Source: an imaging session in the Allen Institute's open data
# The neuron that peaked too late: licking and the slow aftermath of a drink in mouse motor cortex

One neuron in a mouse's motor cortex was given control of a water spout. Whenever the cell brightened, the spout crept closer. The cell did brighten, but most strongly in the two seconds after the water had come, when its activity could no longer earn anything. Over ten minutes successes became rarer, probably in part because the image was fading.

The cells around it help explain the timing. Most were continuously active, in the manner of inhibitory interneurons, and they followed a routine built around licking. As licking began some rose and others fell, whether or not there was water. Seconds after a drink, with the licking largely over, a slow wave lifted about a third of the cells and took some ten seconds to drain away. The neuron in charge of the spout behaved as an ordinary member of this network.

## The circuit and the task

The upper layers of motor cortex mix excitatory pyramidal cells with several kinds of inhibitory interneuron, and carry signals about movement, arousal and reward. A brain-computer interface asks whether this circuit can single out one of its members. In published work with this kind of task, mice improve within tens of trials, and the chosen cell, called the conditioned neuron, gains more activity than its neighbours (Daie and colleagues, 2026, a preprint).

Here 25 hand-picked cells, 150 micrometres deep in primary motor cortex, were imaged through a calcium indicator 58 times a second, for about 100 seconds of rest and then 16 minutes of task. The mouse was a four-month-old female. Her water restriction had begun four days earlier, so she was probably new to training. She carried a genetic driver aimed at excitatory cells, but the records do not say which indicator was used or which cell type carried it.

A tone opened each trial. Fluorescence above a threshold in the conditioned neuron then moved the spout along a 7 millimetre path. Arrival within ten seconds was a hit, and a lick released the water. After a hit, the next trial waited for the neuron to quieten. The 82 trials produced 49 hits and 45 collected rewards.

All sizes below are percentages of a cell's baseline, its brightness in its quieter moments. All measurements come from this one session in one mouse.

## Most of these cells are tonic and coupled

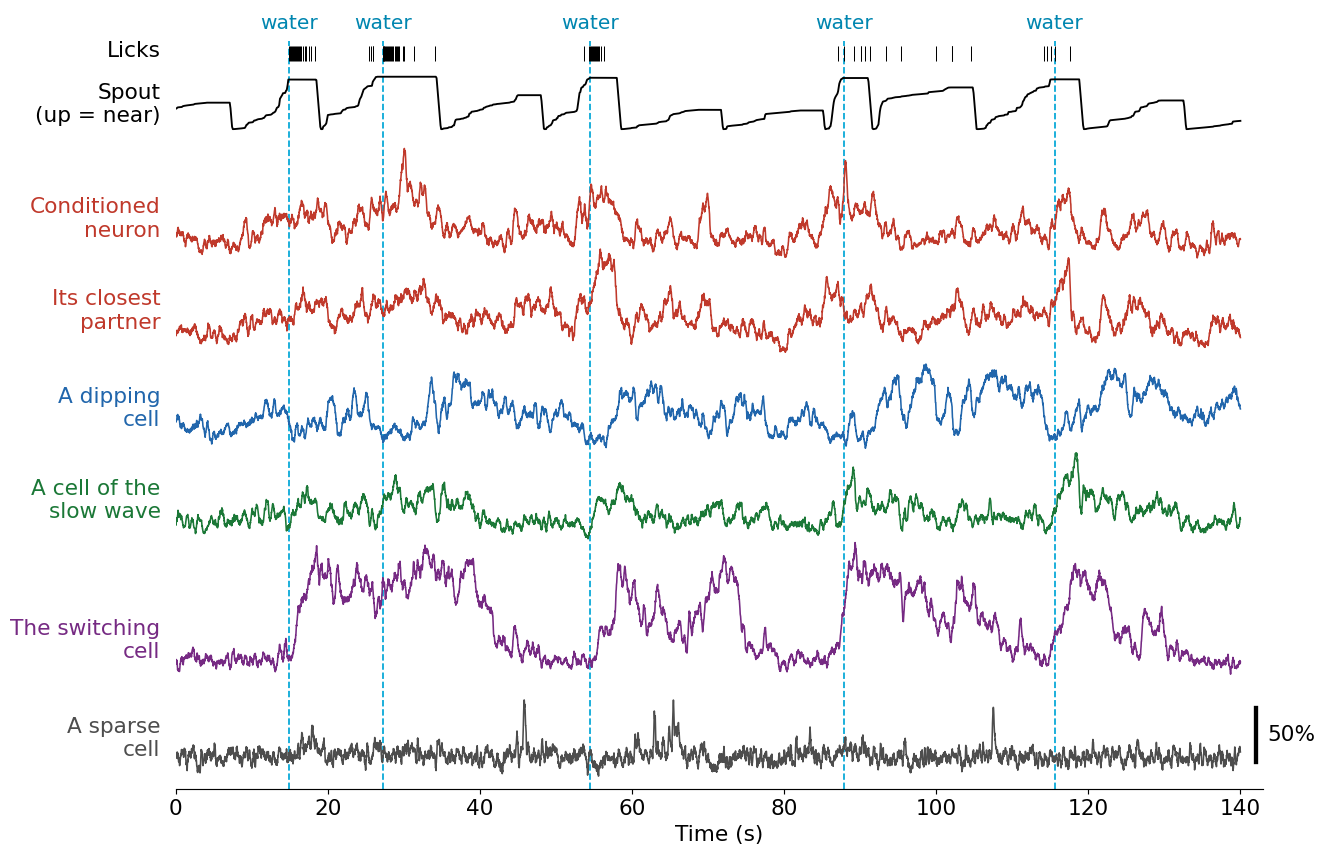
The figure shows six cells across five rewards. The bottom one does what is expected of an upper-layer pyramidal cell: it lies flat, then flashes. Only five of the 25 were like this. These sparse cells produced between 0.6 and 5.8 detectable events a minute, typically 40 to 50% in size and a few tenths of a second long.

The other 20, here called tonic, wandered up and down. Their fluctuations persisted for a median of 2.1 seconds, against 0.2 to 0.6 seconds in the sparse cells, and typically spanned 44% of baseline. They went down almost as readily as up. Their median skewness, a measure of how much a signal is dominated by rare peaks, was 0.3, against 1.2 in the sparse cells.

The tonic cells were also coupled, though not in unison: the median pair correlated at 0.19, and three pairs in ten were opposed. The rest of the sample predicted a median 55% of a tonic cell's variance in held-out stretches of time, but only 6% of a sparse cell's, whose weaker signal accounts for some of that gap. The pattern of which tonic cells went with which was already there at rest, and resembled the pattern during the task (correlation 0.68).

In visual cortex, identified interneurons have frequent events and little skew, whereas pyramidal cells have rare events and high skew (Dipoppa and colleagues, 2018). Interneurons also pool input from many neighbours, which would make them alike. So one guess is that many of these cells, the conditioned neuron included, are inhibitory. No marker confirms it, and the mouse's driver, if it controlled the indicator, points the other way. Picking bright, busy cells by eye would favour tonic cells of any type, so four in five describes this sample and not the cortex.

## The conditioned neuron follows licking and ignores the tone

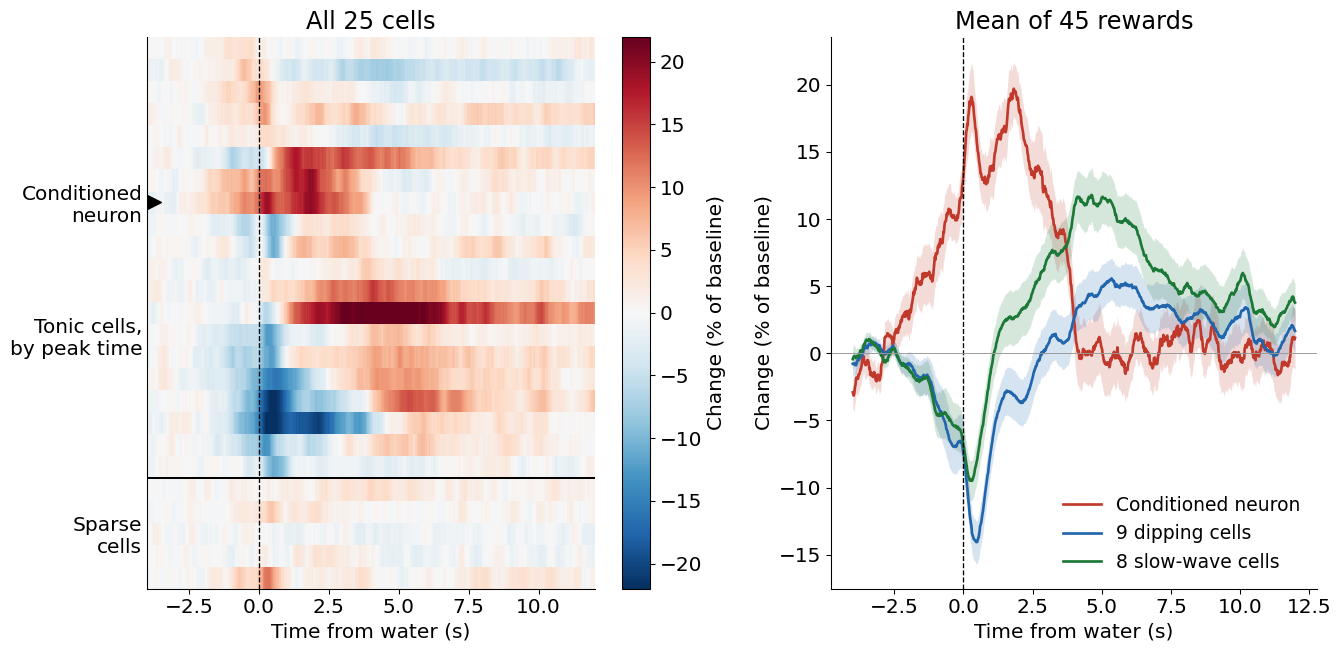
The left panel shows every cell around the moment of reward, and the right shows the conditioned neuron and two overlapping sets of cells with their standard errors. Twenty cells changed reliably, by 3% or more, at some point in this sequence. The other five, three of them sparse, did little or nothing. The order in which the tonic cells peaked repeated between odd and even rewards (rank correlation 0.67).

The conditioned neuron climbed by 8% as the spout closed in. A climb is guaranteed, since that is what moves the spout. But it then kept going, with one peak just after the water and another at about two seconds. Under the original rule it stood 30% above baseline in the last second before arrival, 40% in the half second after water (p = 0.001), and still 34% between 1.5 and 3 seconds. That later level clearly exceeded the approach only after the rule was eased, when less activity could bring the spout in (33% against 21%). The cell was back down by about four seconds.

In the first 51 trials, before the rule was changed, the three seconds after each arrival made up 12% of the time but held 36% of the cell's above-threshold signal, as much as the trials themselves. Much of this waste is built into the task, because the spout tends to arrive in the middle of a bright spell. Random signals with equally slow swings, run through the same rule, put 35% of their output there, in 18% of the time.

The tone had no detectable grip on the circuit. On the 33 trials that followed a miss, when no drinking response was still fading, none of the 25 cells responded reliably to it, and the conditioned neuron changed by less than 1%. Many cells did change around tones that followed a hit, but those tones fell in the tail of the reward sequence. No cell responded reliably when a trial ran out of time.

The conditioned neuron also had a near twin, correlated with it at 0.76 in the task and 0.79 at rest. The two shared no frame-to-frame noise, so they were not overlapping views of one cell body. Together the other cells predicted 68% of the conditioned neuron's variance. It probably draws on input related to mouth movement or the contact that goes with it, which reaches its neighbours too. Its early climb could be preparation to lick, a response to the nearing spout, or a chance rise that brought the spout in. The closed loop makes these hard to separate.

## The first lick splits the network, with or without water

While the conditioned neuron rose, nine tonic cells fell. They dropped by an average of 12% in the first second after water, and did so on 40 of 45 rewards. Dipping cells identified on half the rewards fell by 11 to 13% on the other half. Most recovered within a second or two, but one stayed down for about four. The fall usually began before the water, as did the licking, which led it by a median of 0.9 seconds.

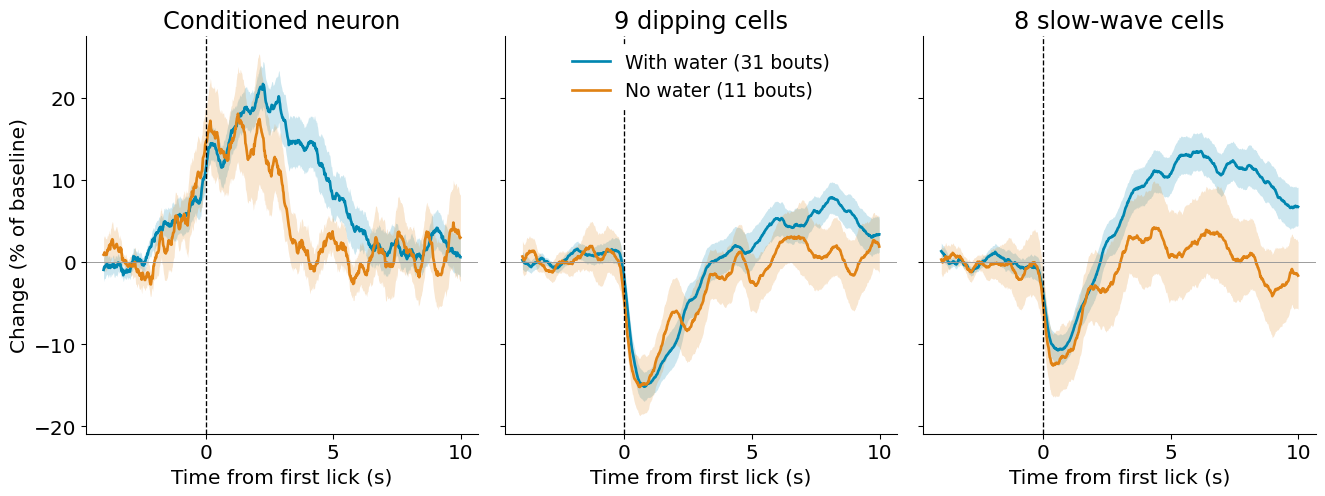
The mouse sometimes licked a spout that gave nothing, and these bouts separate the act from its payoff. The figure compares 11 dry bouts with 31 rewarded ones, all beginning at least eight seconds after the previous water. Over the first two seconds, the conditioned neuron rose by 16% with water and 15% without. The dipping cells fell by 12% with water and 11% without. Across all 25 cells, the two patterns were almost identical (correlation 0.96). What looks like a reward response is largely a response to licking, or to the expectation that accompanies it.

The match is less secure for the conditioned neuron. Dry bouts mostly came when its own activity had drawn the spout near, its rise was only 6 to 11% when briefer bouts were counted, and it stayed up longer with water.

The dip was abrupt. The nine cells held level until the last tenth of a second before the tongue made contact, when the earliest was already 8% down, so the movement probably starts it ahead of the touch. They were halfway down about a tenth of a second after contact, and reached bottom at about 0.7 seconds.

Licking reversed the usual relation between the two sides. With slow drifts set aside, the conditioned neuron and the dipping group rose and fell together at rest (correlation +0.41) and in parts of the task far from any lick (+0.29). With licking included, the correlation became −0.20.

The probable mechanism is a common drive that normally carries both groups, overridden during licking by inhibition of one of them or by withdrawal of its excitation. Interneurons that inhibit other interneurons are well known in cortex and could do this. The conditioned neuron is unlikely to be the sole source, because it began climbing about two seconds before the first lick while the dipping cells stayed level.

## A slow wave outlasts the drink

Eight tonic cells, five of which had just dipped, then rose above their starting level. Together they peaked five seconds after the water, 12% up. After the 17 rewards that had no successor for 20 seconds, the wave reached 15%, was still at half height at 10.6 seconds, and was gone at about 13 seconds.

Continued licking does not explain it. The lick rate had fallen from 5.1 a second just after the water to 0.5 a second by the time of the peak. On the 26 rewards with no licks at all between four and seven seconds, the wave averaged 14% in that window. Nor did it need the next tone: it was about as large when the tone was delayed (9% against 11%). No such wave followed a miss, although the spout withdrew and a tone sounded then too. A sluggish indicator is also unlikely, since several of the same cells could fall within a fraction of a second.

During a later run of rapid rewards, the waves merged and the cells stayed high. Each reward then raised them by only 3%, against 13% earlier, while the dip kept its full size. This needs no ceiling on their activity. Each wave rose as the previous one drained, and simply adding overlapping waves predicts a step of 4%.

Whether the wave needs water is unsettled. It averaged 12% after rewarded bouts and 3% after dry ones, but the dry bouts were few, variable and shorter, and began from a higher level. The difference was not reliable for these bouts (p = 0.12), became so when briefer ones were counted, and shrank to between 2 and 7% once the starting level was allowed for.

Other work shows that interneurons expressing the peptide VIP are recruited by reward across the cortex, some promptly and some after a delay, and that they also follow arousal (Szadai and colleagues, 2022). A neuromodulator such as acetylcholine acting on cells of this sort would suit the slow time course. That is a guess. Swallowing, or a change of posture after drinking, would go unseen by the lick sensor and could also contribute.

## One cell behaves like a switch

The largest member of the slow wave, purple in the first figure, had two distinct conditions. When off, it lay flat, about 3% above baseline, for as long as 47 seconds. When on, it fluctuated around 56%. It was on for 62% of the task, in episodes with a median length of 14 seconds. The longest lasted 131 seconds and spanned the run of rapid rewards.

Sixteen rewards found this cell off. In 15 it was on within 4.5 seconds, typically after about one. The same was true of only 3 of the 19 misses that found it off, and of 30% of arbitrary off moments. It switched off a median of nine seconds after the latest lick.

Its state was thus a rough record of whether the mouse had recently been at the spout. Water was not essential, since the cell also came on after some dry bouts, occasionally without any licking, and during rest. A firing threshold sitting in the middle of the network's slow swings would be enough to produce such a switch. Currents that sustain firing within the cell are another possibility.

A second cell switched on a still longer timescale. It stayed about 70% above its task baseline throughout rest, faded during the first minute of the task, and was active for under 3% of the remaining time. Its few brief returns are unexplained.

## Hits dwindled as the image faded and the network sagged

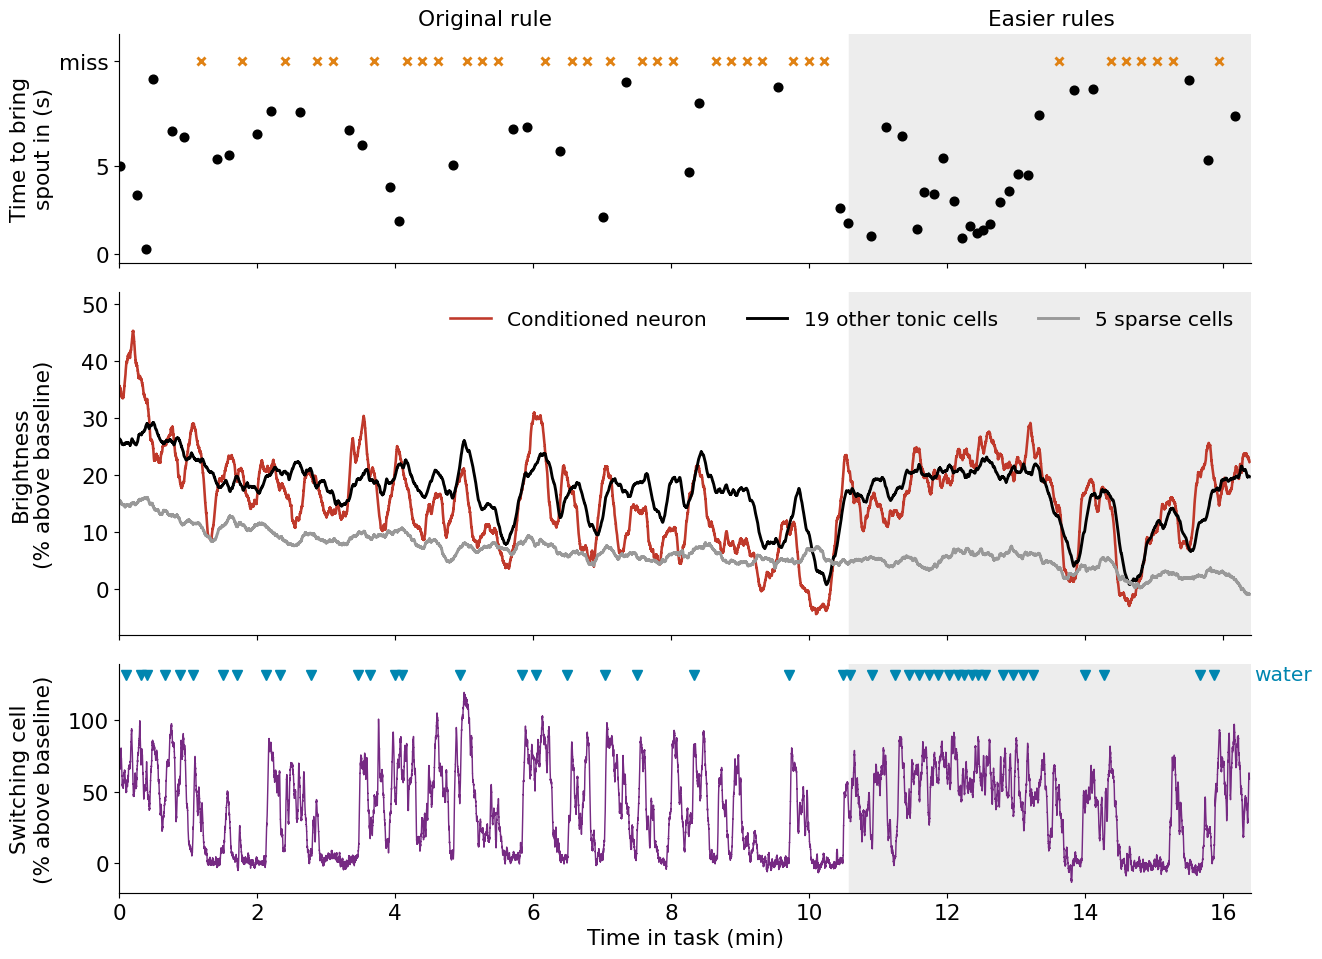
The figure follows the session from start to end: trial outcomes at the top, slowly averaged brightness in the middle, and the switching cell below. Under the original rule, hits fell from 8 of the first ten trials to 3 of trials 41 to 50. The conditioned neuron's level during trials fell from 19% to 7%. It was unexceptional in this: 23 of the 25 cells declined, and 11 declined more. The selective gain reported in trained mice did not appear.

From trial 52 the experimenter made the rule much easier, then tightened it in steps. Nineteen hits came in a row. Then, with the spout still 1.6 times as sensitive as at the start, only 5 of the last 12 trials succeeded.

Two processes seem to underlie the swings in brightness. One was a steady fade, probably bleaching or drift of focus. The sparse cells lost about 7% over the first 50 trials and never regained it, so such a fade could account for roughly half of the conditioned neuron's decline. Against a fixed threshold this was costly: with the fade undone, the same activity would have earned five or six hits in trials 41 to 50 instead of three.

The other process was reversible. The other tonic cells averaged 23% at the start, 13% in trials 41 to 50, 19% during the run of hits and 12% at the end. With the fade set aside, they stood 10% lower after half a minute without water than just after a drink. The sparse cells differed by only 1.5%.

Missed rewards might thus let the network sag and carry the conditioned neuron away from its threshold, but there was little sign of such a vicious circle. Under the original rule, hits were as common after a miss (13 of 26) as after a hit (11 of 24), and the network's level just before a tone did not predict the outcome (p = 0.65). The deepest slump under that rule ended without any reward: the tonic cells jumped from about zero to 16% in four seconds, before the tone, before any lick, and some ten seconds before the rule was eased. Arousal, which was not measured, may drive both the cells and the success rate.

The circuit also had a poor teacher. The threshold lay 31% above the conditioned neuron's baseline, while noise in a single frame was about 17%. The cell mostly moved the spout by raising the odds that a flicker would cross the line. Averaged over a quarter of a second, the same activity would have delivered only a fifth as much drive. The spout also lagged the cell at times by half a second, and late in the session by more than a second. Failure to learn in these conditions says little about whether such a cell can be trained.

## How much could be movement of the brain?

Licking shifts the brain, and a cell that slides out of focus dims without changing its firing. The estimated depth of the image shifted by a net 4 micrometres on average around rewards, and by more than 10 on 18 of the 45. Motion predicted a median 6% of the tonic cells' variance and 18% of the conditioned neuron's.

Discounting everything that the logged motion could explain reduced the dip from 12% to 10% and the slow wave, averaged from four to seven seconds, from 10% to 7%. It cut the conditioned neuron's rise just after water from 16% to 7%. This is a severe test, because real licking signals coincide with motion. On the 15 rewards with little net change in depth, the dip was 14% and the conditioned neuron's rise 13%. The sparse cells did not dip, and a uniform background glow could not push cells in opposite directions at once.

The sequence is therefore probably neural, with the size of the conditioned neuron's response its least certain part. Motion was logged only once a second, so quick jerks as the tongue moves cannot be excluded.

Taken together, these cells report what the mouse is doing on three timescales: a split within a fraction of a second of licking, a wave lasting about ten seconds, and a shared level that drifts over minutes. The conditioned neuron took part in the split and the drift, and showed no sign of breaking away from its neighbours to answer the tone.

